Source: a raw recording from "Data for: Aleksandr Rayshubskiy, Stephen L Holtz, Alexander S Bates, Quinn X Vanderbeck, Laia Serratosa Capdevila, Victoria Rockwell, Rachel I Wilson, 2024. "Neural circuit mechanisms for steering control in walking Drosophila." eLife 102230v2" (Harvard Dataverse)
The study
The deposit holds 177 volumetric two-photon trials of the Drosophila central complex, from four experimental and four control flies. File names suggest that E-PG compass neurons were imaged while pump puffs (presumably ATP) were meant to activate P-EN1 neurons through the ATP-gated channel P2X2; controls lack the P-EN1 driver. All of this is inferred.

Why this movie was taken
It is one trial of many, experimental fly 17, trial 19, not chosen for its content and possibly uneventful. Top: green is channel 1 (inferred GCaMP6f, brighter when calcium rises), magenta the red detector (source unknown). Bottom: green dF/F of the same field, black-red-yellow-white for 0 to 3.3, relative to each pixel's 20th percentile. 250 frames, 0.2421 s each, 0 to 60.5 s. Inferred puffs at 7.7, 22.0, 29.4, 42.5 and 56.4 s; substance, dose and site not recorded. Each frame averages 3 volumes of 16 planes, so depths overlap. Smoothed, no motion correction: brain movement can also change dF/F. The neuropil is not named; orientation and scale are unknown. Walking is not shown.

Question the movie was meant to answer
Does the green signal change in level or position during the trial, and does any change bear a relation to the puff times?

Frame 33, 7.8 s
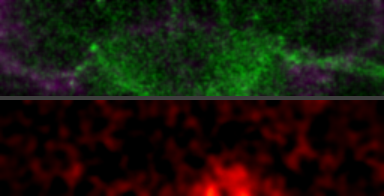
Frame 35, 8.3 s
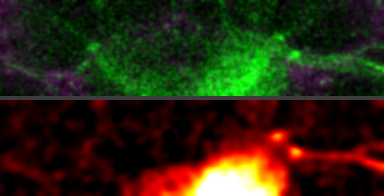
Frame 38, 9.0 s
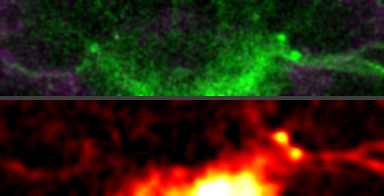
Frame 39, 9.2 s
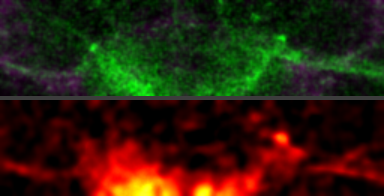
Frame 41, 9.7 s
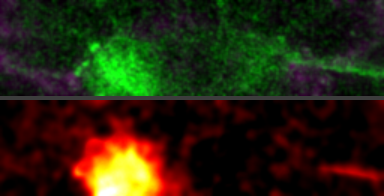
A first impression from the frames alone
One ring site captures the compass after every puff, wherever the bump was. Seen: the same edge saturates at 8.3, 22.6, 30.1, 43.0 and 57.1 s, starting from an already active edge, from weak activity opposite, from the patch interior, from near silence and from a bump opposite. No other edge surge there comes close. Established: P-EN input normally acts as an offset that shifts the bump. Inference: local P2X2 drive may impose an absolute position rather than a fixed displacement, which differs from the usual velocity-input picture.

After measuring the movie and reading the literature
Puffs send fly compass to one spot
After all 16 scorable puffs in two flies, presumably of ATP onto turn-signalling neurons, activity in the fly's internal compass jumped to about the same part of the ring wherever it had been before, an effect the authors already state in their methods.

First, the limits. Only two of four experimental flies and one of four controls were tested; the ring's lower part lies outside the field; the pipette was not moved; and the control is not perfectly clean.

The fly's compass neurons form a ring on which a patch of activity marks heading. P-EN neurons normally push the patch round as the fly turns. The first reader saw each puff light the same edge and proposed that local P-EN1 drive sets an absolute position.

The observation holds. In the main movie the edge rose to dF/F 3.0-3.7 after 5 of 5 puffs, against at most 0.88 outside the post-puff windows, from different starting states, although at 7.7 s it was already brightening. Across 16 puffs in four movies of two flies, a fixed end position predicted the outcome better than a fixed shift in 15. Whole-field maps, which need no ring centre, agreed between puffs (mean r 0.93 and 0.88 after; 0.41 and 0.57 before). Three puffs landed 25-33 degrees off, and fly 19's slope was too uncertain to decide.

Processing does not explain it: lateral motion was under 0.6 pixel and clipping mostly a display limit. Depth averaging and cropping do affect the place: the left edge rose too in 15 of 16 puffs, so the true centre may lie below the field, where a sweep would also be hidden.

The control showed no fast response in 9 puffs (p=0.54). However, all 5 puffs given while its edge was silent were followed within 1.9 s by a smaller surge; 42 of 78 silent frames were too. The window was chosen afterwards and that fly surged repeatedly without puffs, so this is weak, but I no longer call the control blank.

Capture over fixed shift is therefore supported in these two flies. The cause is inferred: a puff at a fixed place should recruit the same P-EN1 cells, and ring competition could suppress the rest. It need not contradict the velocity-input picture, where cells at the current bump are modulated. Capture is brief, dispersing by about four seconds.

The source paper says it outright. Its Methods put the pipette in the centre of the protocerebral bridge and state that 'the bump tended to jump to the same location in every trial', which the authors exploited when timing puffs; starting positions are therefore not a random sample. Captions indicate that jumps and controls are plotted; figures were not viewed. A modelling paper reports bump jumps under direct optogenetic drive. Only the slope and time course remain, and they are minor.

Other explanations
1. Fixed offset from pre-puff phase: about 3%. Beaten in 15 of 16 puffs, but pre-puff phases are not random because the authors timed puffs by hand, especially limiting in fly 19.
2. Brain motion or focus: about 1%. At most 0.58 px at puffs in the four experimental movies; the control moved more (up to 1.14 px) without the fast response. Axial motion only indirectly tested, by red intensity (changes up to 5.1%).
3. ATP or puff effect without the P-EN1 driver: about 6% as a contributor. In the control the 0.5-1.2 s window shows nothing (p=0.54), but the 1.2-2.4 s window, chosen after seeing the traces, shows a small rise (0.36, p=0.047 uncorrected for three windows). All 5 puffs from a silent edge were followed by an edge surge within 1.9 s, against 42 of 78 silent frames overall and 13 of 30 away from puffs. It is slower (onset 1.0-1.5 s against 0.14-0.70 s) and smaller than in the main movie, and that fly surges spontaneously every few seconds, so coincidence or hand timing is likelier. The paper calls control jumps coincidental.
4. Coincidence in the experimental flies: below 1%.
5. Imposed drive added to an old bump, not a moved bump: about 10%, overlapping the best explanation. For: left-edge activity rises too, and in trial 13 at 7.7 s left-interior activity only fell from 1.11 to 0.62. Against: elsewhere earlier activity mostly falls.

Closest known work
Nearest: PMC12279373 (opened), same dataset, same effect stated in words. Left as new: only the pre/post slope and the time course, not seen in the passages read.
PMC9286743 (opened): model paper reporting that Kim et al. 2017 showed local optogenetic stimulation of compass cells makes the bump jump to and persist at the stimulated place; in the model, large phase differences make it emerge anew and not slide. Differs in driving compass cells directly and in persistence.
PMC5440168 (opened): P-EN activation excites E-PG neurons ex vivo; no fixed landing site.
PMC10881397 (opened): ATP/P2X2 in the medial bridge, in PFL2 cells; same method, different cells.
PMC6150698 (opened): functional connectome of these cell types; passages read do not address bump capture.
Green et al. 2019 (cited by the source for procedure and jumps) and Green et al. 2017: ids tried from memory were not in the open collection; unread.

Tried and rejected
Fixed-displacement model. Motion in the red channel, all five movies. Circular-shift null: post-puff phase not significant alone in fly17_trial13 (p=0.058) or fly19_trial19 (p=0.16, two puffs), edge rise significant in both (p=0.008, 0.004). In the main movie the later 1.2-2.4 s window is not significant (p=0.11), fitting a brief effect. Five ring centres: with equalised weights one fly 17 puff goes to about 0 deg, and with the lower centre displaced positions also cluster (R 0.68 and 0.84), so angles are not absolute. Sweep through the visible top: at most 0.28 dF/F in 15 of 16 puffs, 0.75 in trial 13 at 17.2 s; the hidden bottom cannot be tested. fly19_trial11 unusable. All five extra openings used, so fly 22, fly 23 and three control flies are untested.

